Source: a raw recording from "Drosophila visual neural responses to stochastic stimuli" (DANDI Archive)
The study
The authors imaged motion-detection neurons in the optic lobe of living fruit flies viewing visual stimuli, and altered ion channel expression in single cell types to ask how input timing sets speed tuning. T4 (light edges) and T5 (dark edges) are direction-selective; T4 receives excitation from Mi1 and Tm3 and inhibition from Mi4 and CT1.

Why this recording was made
It is one of many, and by its label (T4T5_GC6f_Mi1) a genetic control: Mi1 driver, no manipulation. Female fly; two-photon imaging (930 nm) of T4/T5 expressing GCaMP6f, brighter when calcium rises. Left: fluorescence, fixed contrast. Right: dF/F against each pixel's 25th percentile in this clip, -46.6% (black) to +494% (white), dim pixels damped. 195 frames, 0 to 59.69 s, each averaging 4 raw frames (about 0.31 s), raw frames 1-780 of 12762; times assume 13 Hz (a header says 3 Hz). Frames appear already motion-corrected, so black margins or jumps may occur; bleaching is uncorrected. Scale and stimulus times are not stored; horizontal stripes or uniform flicker are probably stray stimulus light. The picture may be rotated or mirrored. The clip was not chosen for its content and may be uneventful.
Question for the movie: does T4/T5 fluorescence change during this minute, and if so where, when and for how long?

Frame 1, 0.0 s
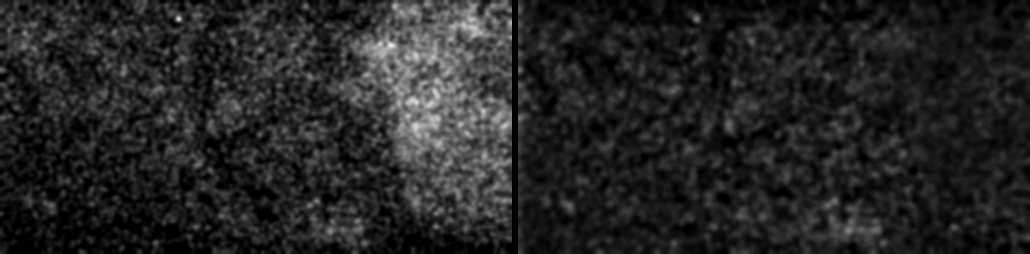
T4 and T5 neurons are the fly's first strongly direction-selective motion detectors. T4 dendrites in the medulla compare Mi1 and Tm3 excitation with Mi4 and CT1 inhibition arriving from neighbouring points in space. The relative timing of these inputs should help decide which speeds drive a cell best. T5 does the equivalent for dark edges in the lobula. In other work, both send axons to the lobula plate, where four layers each carry one direction of motion. Preferred motion depolarises the cells, calcium enters, and GCaMP6f brightens within a fraction of a second, fading over somewhat longer. This fly carries the Mi1 driver with no channel manipulation, so its T4/T5 responses serve as the normal reference.

The cells look close to baseline now. Resting fluorescence is concentrated in one broad region at one side of the field, probably densely packed T4/T5 neuropil, possibly lobula plate terminals, though the frame cannot identify it. That region is nearly dark in dF/F, so its brightness reflects much indicator rather than raised calcium. Elsewhere labelling is sparse, and the close-up's grainy flecks fit photon noise better than active terminals. A faint dF/F patch at the field's edge, beside the bright neuropil, could be weak activity, but one frame cannot show that.

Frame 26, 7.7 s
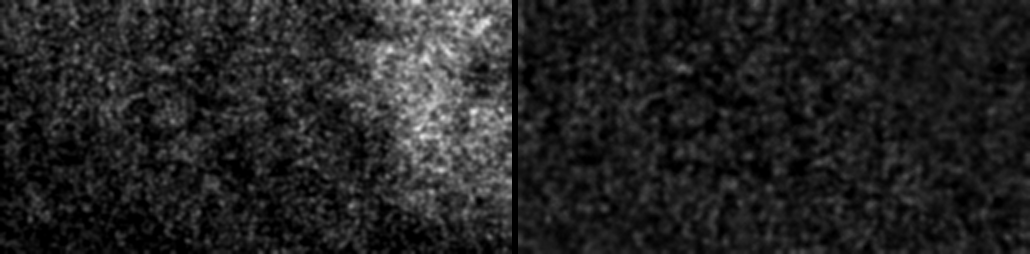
The T4/T5 population stays close to rest for most of these 7.7 s. Its densely labelled neuropil keeps about the same brightness and remains nearly dark in dF/F. Bright flecks change place from frame to frame, as photon noise would, whereas a calcium transient should brighten a connected patch of neurites and then fade.

Three weak patches do behave that way. The one beside the neuropil at the start is gone within 0.6 s, and another at the field corner farthest from the neuropil is brightest at 0.3-0.6 s and fades over the next second. Both could be the tail of activity that began before the clip. A third, between that corner and the middle of the field, rises by roughly 60% at 4.3 s and dwindles over about a second. The tissue stays aligned throughout, so a sideways shift does not produce them, though a small focal change cannot be excluded.

Otherwise the quiet suggests that no strong preferred motion reached these cells, or that responses were too small or sparse to clear the noise. Without stimulus times, it says nothing about whether their Mi1 input was active.

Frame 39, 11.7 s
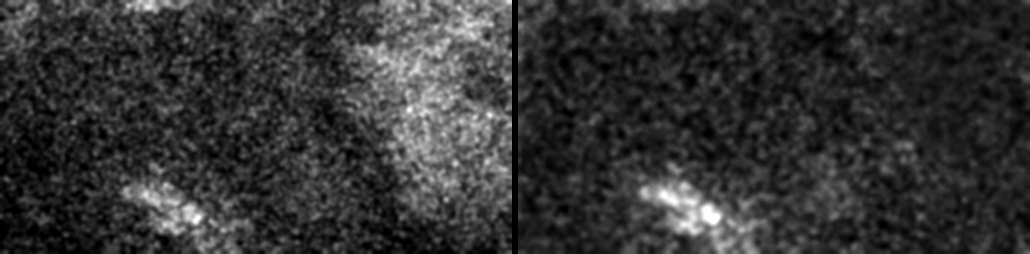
A local group of T4/T5 neurites has now responded, the first strong calcium rise of the clip. It appears at 11.4 s at one margin of the field, outside the brightly labelled neuropil, after near rest at 11.1 s. By 11.7 s it is an elongated, connected patch several times its baseline and lies farther into the field. Noise would not brighten adjoining processes together, and the neuropil stays aligned, so tissue movement is an unlikely cause. A second, smaller rise appears at the opposite margin.

Weaker activity came first. Neurites in the corner farthest from the neuropil brighten from 8.3 s, joined at 9.2 s by two patches nearer the neuropil that peak at 9.5 s; all fade by about 10.5 s. The background light also starts to lift across the whole field at about 8 s, which suits stray light from a brightening screen. T4/T5 columns map visual space, so such local activation would fit a moving edge exciting a few neighbouring columns, probably in one direction layer, but that is a guess.

The region I called sparsely labelled therefore holds responsive processes with low resting GCaMP6f. The bright neuropil shows no comparable rise, which weakens my suggestion that it contains the active lobula plate terminals.

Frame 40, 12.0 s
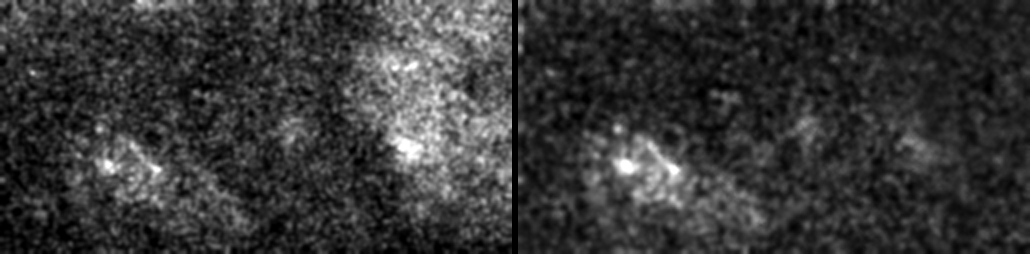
The T4/T5 calcium response is shifting to neighbouring neurites instead of simply fading in place. Within 0.3 s the first-activated stretch falls most of the way back to baseline, while processes just beside it brighten, including two compact spots, possibly synaptic swellings, and a thin oblique neurite. The small active spot at the field's edge and the dense neuropil's outline stay roughly where they were, so a shift of the whole brain does not explain this, though local tissue movement could contribute. A moving edge exciting successive columns would produce such a sequence, with GCaMP6f falling quickly behind it, but two frames cannot establish a travelling response.

Activity may also be spreading to other sites. Compact foci brighten inside the dense neuropil, one with a modest dF/F rise, and a weak patch appears between the two regions. My earlier view that the neuropil was unresponsive now looks premature: its high resting fluorescence makes a real calcium rise look small in dF/F.

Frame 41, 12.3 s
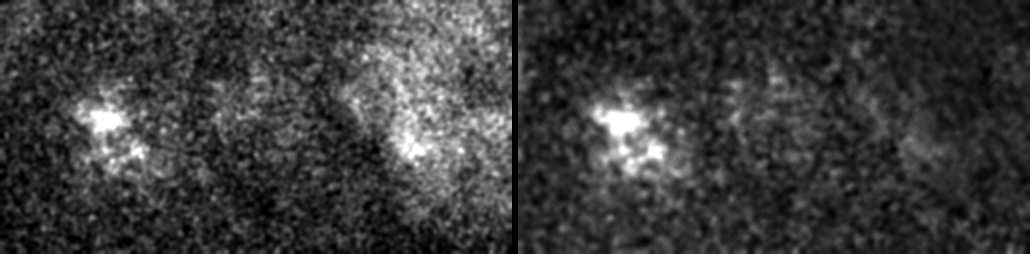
The T4/T5 response grows and moves on again, which strengthens the case for a travelling activation. A broad cluster of neurites that was nearly silent 0.3 s ago, apart from one small spot, now saturates the dF/F scale (about +500% or more). A smaller knot with a few linked swellings brightens beside it. Meanwhile the oblique neurite and the compact spot beside it are no longer distinct, and the faint trailing stretch nearer the dense neuropil drops to near baseline. GCaMP6f can decay this fast after brief calcium entry, so different processes probably fire in turn, as when an edge crosses successive columns.

The weak patch between the regions also fades while a diffuse one appears next to it, farther from the neuropil. Local tissue movement could contribute, but the neuropil's lower focus stays in place, arguing against a shift of the whole field. That focus shows only a weak dF/F rise, while the upper foci have dimmed, so evidence for a neuropil response remains modest.

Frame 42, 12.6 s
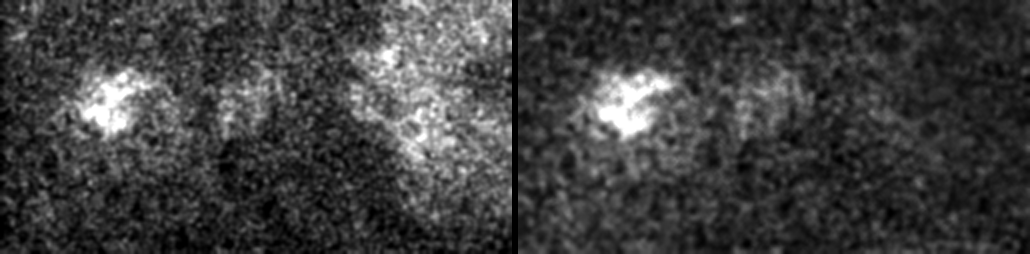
The T4/T5 response continues, with calcium staying high in part of the active cluster while its surroundings change. The cluster's core still saturates the dF/F scale, as expected if calcium entry continues or GCaMP6f has not yet decayed. An oblique branch with compact swellings brightens on one side, while the knot and linked swellings on the opposite side fall to near baseline. Activation therefore appears to advance across neighbouring neurites and fade behind, as a moving edge would produce, though the stimulus is unknown.

The diffuse patch between this cluster and the dense neuropil strengthens slightly, so it is probably a weak response in other T4/T5 processes rather than noise.

In the neuropil's border the lower focus has now dimmed while another brightens nearer the upper margin, the same direction of advance as in the cluster. The tissue has hardly moved since 12.0 s, so a shift is a poor explanation. The border's rise over its own baseline was about half at 12.0-12.3 s, small beside the cluster's. It is probably a weak response in step with the main one, diluted by high resting fluorescence.

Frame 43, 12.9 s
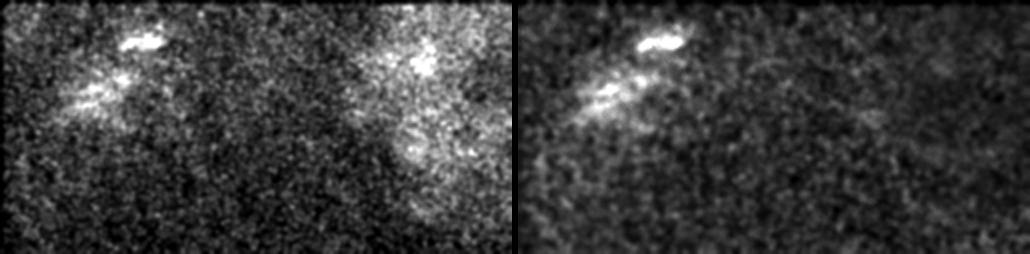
The T4/T5 activation moves on again toward the upper margin, and the processes behind it shut down. The saturated cluster's lower part falls close to baseline, leaving oblique, partly parallel strands, while a separate short process above it goes from near rest to the top of the dF/F scale. Since 11.4 s the most active neurites have lain progressively nearer that margin, by now crossing more than half the field, at a roughly steady pace. Successive columns excited by a passing edge would do this, each staying bright for only about 0.6 s.

A thin dark margin at the top edge shows that motion correction shifted this frame, but the residual displacement of the neuropil is under 2% of the field height and could not carry activity this far. A change of focal depth could still add or hide individual strands. The diffuse patch toward the dense neuropil vanishes at the same time.

In the neuropil's border the brightest focus has also moved nearer the upper margin, keeping pace with the outer neurites, although its dF/F change stays small.

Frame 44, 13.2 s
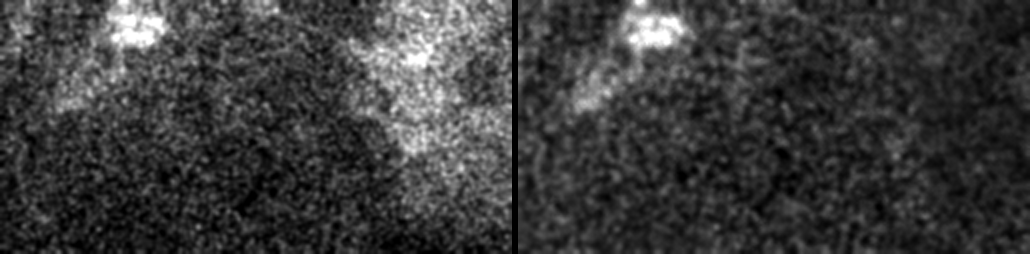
Calcium stays high in the upper T4/T5 process, and the active area there widens, while the oblique strands below it decline. The short process seen at 12.9 s is now a thick cluster of swellings reaching the edge of the field, with a faint neurite trailing below. The strands leave a dim, diffuse residue near where they were, the graded tail expected of GCaMP6f after calcium entry slows.

The tissue slips back by less than 2% of the field height as this frame realigns, which slightly relocates the upper cluster and the dense neuropil's brightest focus together. That small step does not explain the widening, since the adjoining tissue was dim before; further calcium entry into neighbouring processes does. The front of activation has now almost reached the upper margin, as expected if columns are still being excited in turn.

The neuropil's border beside that margin also rises, by roughly 40% over its own baseline, so a weak response accompanies the main one there too.

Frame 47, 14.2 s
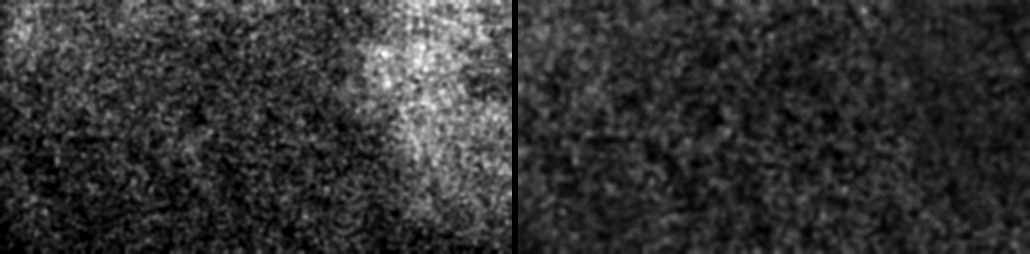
The T4/T5 response leaves the imaged area here, and the active neurites return to baseline within about 0.6 s. The upper cluster is weaker by 13.5 s, though two compact swellings at the margin stay bright, and only a trace remains there at 13.8 s. The oblique strands fade over the same steps. This quick loss fits calcium entry stopping, then extrusion and buffering clearing calcium while GCaMP6f relaxes.

The front took about 2.5 s to cross the field from margin to margin, yet single sites stayed above half their peak for only about 0.6 s. The long episode is therefore different columns firing in turn, and it may continue beyond the field. A separate diffuse patch in the corner farthest from the neuropil rises as the front leaves, peaks at 13.8 s and is still fading at 14.2 s.

The tissue stays aligned to within about 1% of the field height, so movement does not cause the ending. The background light remains raised although the neurites fall silent, as stray light from a screen left bright would. A bright edge exciting mainly T4 is thus a reasonable guess.

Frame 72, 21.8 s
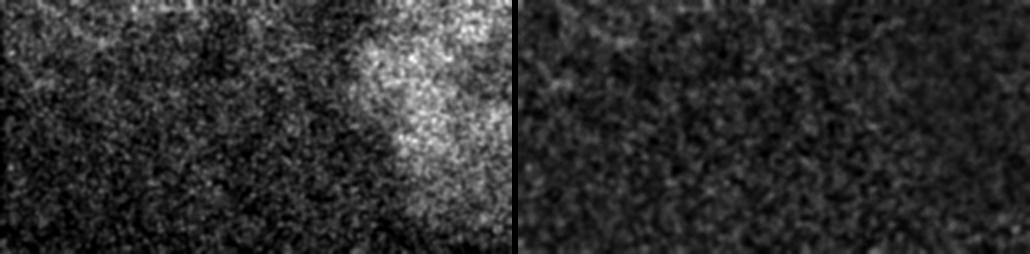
The T4/T5 neurites stay at rest for nearly all of these 7.6 s, so the earlier response leaves no sustained calcium plateau. The diffuse glow in the corner opposite the dense neuropil, clear at 14.2 s, fades by about 15 s, the last of its calcium tail. A small spot outside the neuropil at 20.6 s is no stronger than single-frame flicker. Weak elongated streaks near the upper margin at 21.8 s are more connected than that and could be the start of a small rise.

The dense neuropil keeps its position, outline and unlabelled notch, with little dF/F change, so the focal plane is probably close to where it was. The silence is therefore likely to be physiological: these cells are receiving too little net excitation to admit detectable calcium.

The background light meanwhile stays above its level before 8 s. A raised background without active neurites is more easily stray screen light than calcium. If so, the silence fits a bright but motionless scene, which should drive direction-selective cells little, though the stimulus is not recorded.

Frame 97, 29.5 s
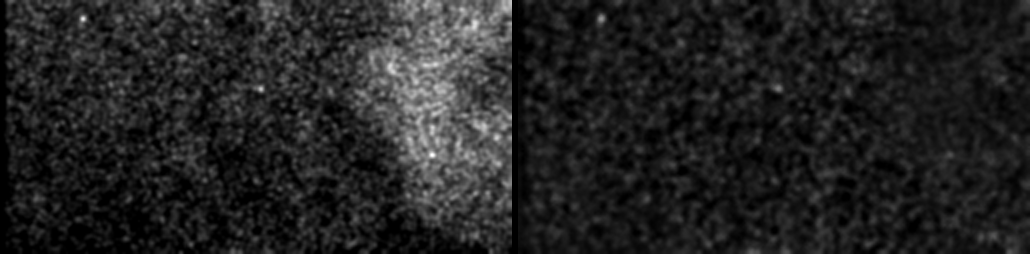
The T4/T5 neurites respond again as one continuous sweep, weaker than the first but running the same way. Faint curved processes near the upper margin brighten briefly around 22.2 s and are gone by 22.8 s. From 23.4 s activity enters at the opposite margin, well outside the dense neuropil, and a diffuse cluster lies progressively farther in at 24.0, 24.3 and 24.6 s. By 24.9-25.2 s it has become several foci, including two compact swellings, nearer the upper margin, which it reaches at 25.8 s. All is quiet by 26.2 s. The crossing again takes about 2.5 s and each site stays bright for about 0.6 s.

The sweep follows the same curved band of neurites as the first, at roughly half the strength. The same columns were therefore probably excited in the same order by another moving edge. The tissue stays aligned, so movement does not carry the signal.

The background light falls between about 24 and 27 s instead of rising, which suits a dark edge dimming the screen. That would favour T5 here and T4 in the first sweep, but cell type is not labelled. The sharp specks at 25.5 and 29.5 s look like noise.

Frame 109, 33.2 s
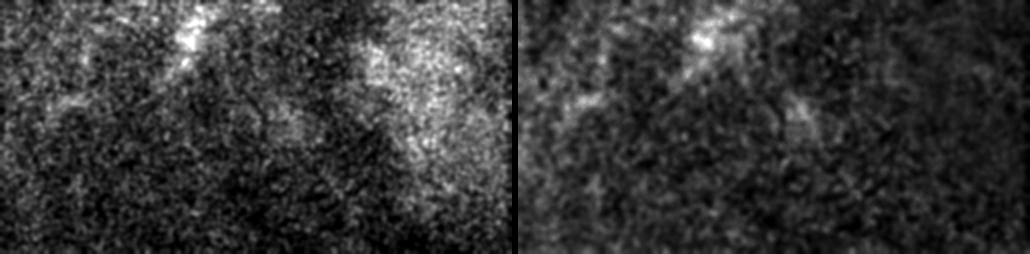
The T4/T5 neurites begin a second strong response after about 6 s of quiet, and this one recruits several separate sites. A thin curved process in the corner farthest from the dense neuropil brightens first, at 32.0 s, and diffuse signal around that corner peaks at 32.3 s. At 32.9 s spots appear at the upper margin, and by 33.2 s an oblique process with compact swellings just inside it has jumped well above baseline. Weaker patches lie on either side of it, one toward the neuropil.

Such scattered, near-simultaneous activation suggests calcium entry into many columns' neurites, as a wide moving pattern or several edges might cause. This time the main activity enters at the upper margin, where the two earlier sweeps left, so the edge may be moving the opposite way. Two frames of it cannot yet establish that.

The background light rises over the whole field from 32.3 s, so a brightening screen probably adds to the faintest, most diffuse signal. The neuropil shifts by under 2% of the field height at 33.2 s, too little to make so many dim sites brighten together.

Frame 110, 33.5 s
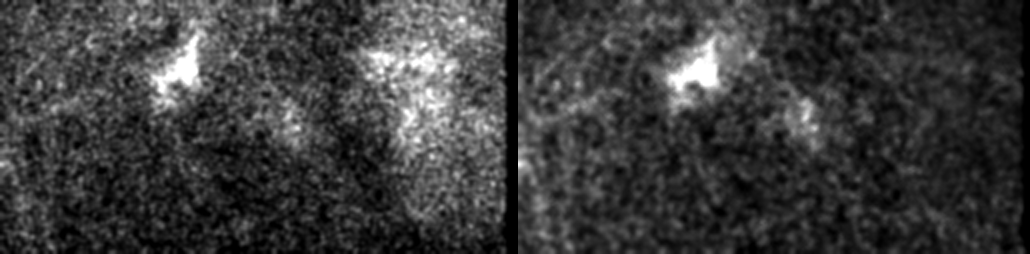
Calcium entry into the T4/T5 neurites strengthens and concentrates at one site. The oblique process of 33.2 s gives way within 0.3 s to a thick, branched cluster that saturates the dF/F scale, centred farther from the upper margin. Its upper stretch dims as tissue below it, only weakly active before, becomes brightest. Neighbouring neurites probably joined as the first ones declined, as a moving edge might cause.

The patch between this cluster and the dense neuropil stays active in nearly the same place, so calcium there is sustained or still clearing, while the weak patch on the far side thins to a faint streak. Activity is therefore not spreading evenly.

A dark margin on the neuropil's side of the field marks a motion-correction shift, and the neuropil itself is displaced sideways by about 1.5% of the field's width. The cluster moves several times farther and at right angles to that displacement, so the tissue shift cannot be its cause. Refocusing could still alter fine detail.

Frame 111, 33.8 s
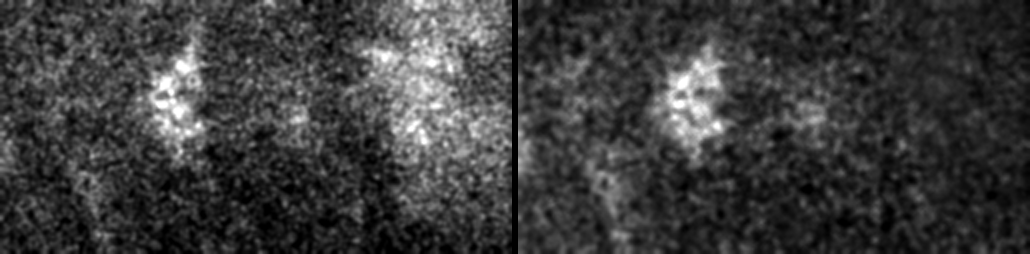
Calcium in the T4/T5 cluster spreads into more neurites while its peak falls. The solid, saturated core of 33.5 s breaks into a mesh of swellings around dark gaps, only a few still near the top of the dF/F scale, and tissue farther from the upper margin, weak or silent 0.3 s ago, is now active. GCaMP6f is probably decaying in the first neurites as calcium enters adjoining ones. The gaps are probably unlabelled or inactive profiles.

The active area has moved away from the upper margin in three successive frames, as an edge crossing neighbouring columns could produce. A thin process with a small ring-like swelling also appears farther along in that direction, on the side away from the dense neuropil.

The middle patch weakens almost in place, and the neuropil's residual displacement is less than 1% of the field's width, which argues against a sideways shift. Refocusing could expose some of the mesh's detail, but it would not readily move the active area steadily one way.

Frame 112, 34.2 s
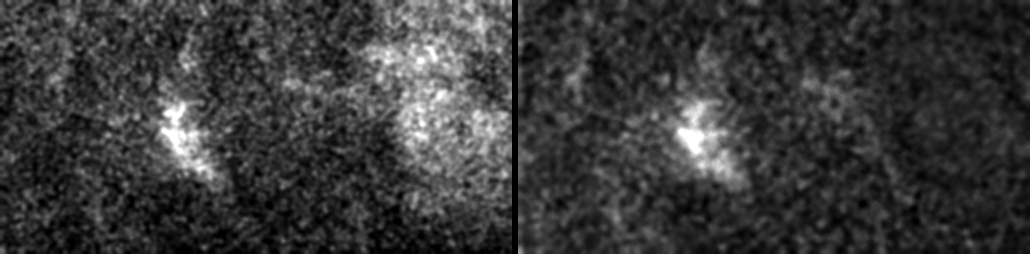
Calcium in the T4/T5 neurites climbs again at the far end of the active cluster as the near end shuts down. The mesh's upper half falls close to baseline, leaving a weak residue toward the upper margin, while a compact core just below it saturates the dF/F scale and an oblique tail extends into tissue that was nearly silent. The peak drop at 33.8 s was therefore not the start of a general decline; fresh calcium entry probably reached neighbouring neurites.

The active area has now moved away from the upper margin over four successive frames at a roughly steady pace, as columns excited in sequence would produce. The neuropil is back in register, so tissue movement does not explain the advance. The mesh's fast loss is no objection either: sites in the earlier sweeps also stayed bright for only about 0.6 s.

The band of neurites involved lies somewhat nearer the dense neuropil than the one used by the two earlier sweeps, which ran the other way. A separate band for the opposite direction would fit adjoining lobula plate layers; in other work layer 3 prefers upward and layer 4 downward motion (PMC5582866). The ring-bearing process has gone, so it was probably not the front of the advance.

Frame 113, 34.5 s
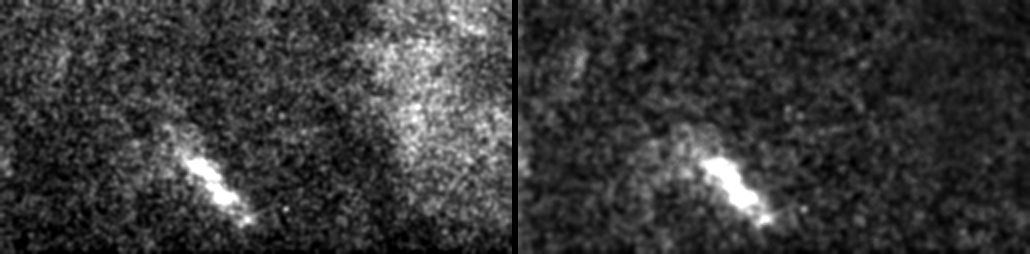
The T4/T5 neurites still have strong calcium entry, now along one elongated, beaded process. What was a modest oblique tail 0.3 s ago saturates the dF/F scale as a thick chain of swellings, with a small bright spot at its far end where tissue was near rest. The swellings could be synaptic boutons or several overlapping neurites.

The previous core falls to a dim, diffuse haze beside the chain's near end. That is the residue expected as entry stops and GCaMP6f relaxes, and it makes a simple sideways shift of one bright process less likely. Activity has now moved away from the upper margin over five successive frames, lately also slanting toward the dense neuropil's side, so successive excitation of neighbouring columns is the better reading.

The middle patch, which I used as a stable reference, has faded, and several neuropil foci dim without a dF/F rise. Refocusing may therefore still shape the chain's sharp outline.

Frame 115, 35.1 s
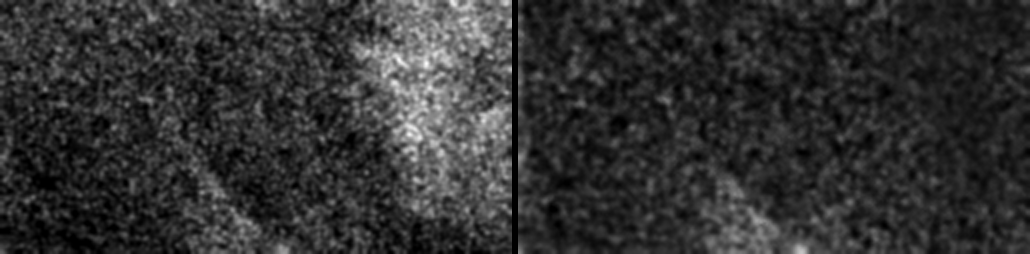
Calcium in the T4/T5 neurites now falls nearly to baseline, with the near end of the beaded chain shutting down before the far end. By 34.8 s most of the chain has dimmed in place, while the small spot at its far tip has grown into a compact, saturated swelling. This staggered change at fixed sites is hard to get from a sideways shift, and strengthens the case for neighbouring neurites or boutons being excited in sequence.

By 35.1 s the tip has also collapsed, leaving a diffuse residue along the chain's far half, as expected when calcium entry stops and GCaMP6f relaxes. This loss is fast, but single sites have stayed above half their peak for only about 0.6 s in each sweep, and the dense neuropil stays aligned with low dF/F, so no focal change is needed.

A faint spot at the field's edge, further along the same path, suggests that activity is leaving the imaged area rather than ending. The main sweep crossed the field in about 2.2 s, opposite to the two before it, and this second strong response lasted about 3 s within view.

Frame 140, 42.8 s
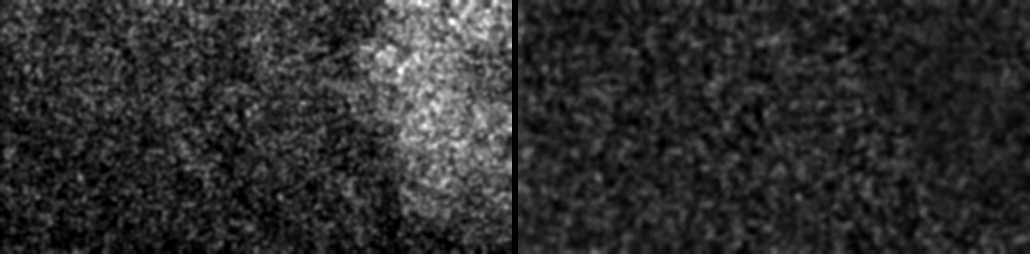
The T4/T5 neurites finish returning to baseline and then stay silent, so the second strong response leaves no calcium plateau. The diffuse residue along the beaded process and the spot at the field's edge are gone by about 35.7 s. This fits calcium entry having stopped by 35.1 s, with extrusion and buffering clearing the remainder while GCaMP6f relaxes. Activity may have carried on outside the imaged area, but nothing re-enters it.

From then until 42.8 s I find no connected patch of neurites above the flicker, although a transient well under a second could escape notice. The dense neuropil stays in register with low dF/F, so a loss of focus is an unlikely reason for the silence. The background light stays raised throughout, as it did after the first strong response. A bright, motionless screen would explain a raised background with silent direction-selective cells.

Responses therefore remain brief sweeps separated by long quiet, with the background higher after the first and third and lower after the second. That would suit cells driven when bright and dark edges alternately cross their receptive fields, but the stimulus is not recorded.

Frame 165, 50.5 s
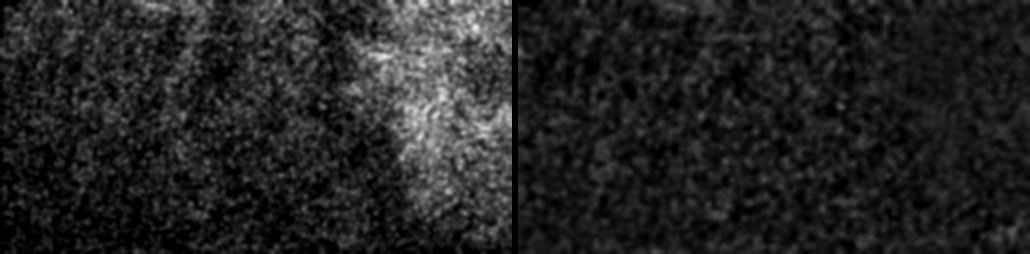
The T4/T5 neurites respond with a fourth sweep, beginning at the upper margin at 44.9 s. Processes with swellings there are bright at 45.2 and 45.5 s, then the active area moves away from the margin. At 46.2 s it peaks as a short oblique, beaded process near the top of the dF/F scale, with a weaker patch beside the dense neuropil. A weaker oblique process lies farther on at 46.8 s, and a cluster reaches the opposite margin at 47.1 s. By 47.7 s little remains; a weak spot at 49.2 s may be small further entry, and the sharp specks at 48.0 s look like noise.

The crossing takes about 2.2 s and follows the same band of neurites, in the same order, as the sweep 12 s earlier. The first two sweeps used a neighbouring band in the reverse order. Two bands, each active for one direction of travel, fit T4/T5 terminals in adjoining direction layers.

The neuropil stays aligned with little dF/F change, so movement is not the cause. The background light falls from about 46.5 to 51 s, so this was probably a dark edge exciting mainly T5. Its response is weaker than that to the probable bright edge, as in the first pair.

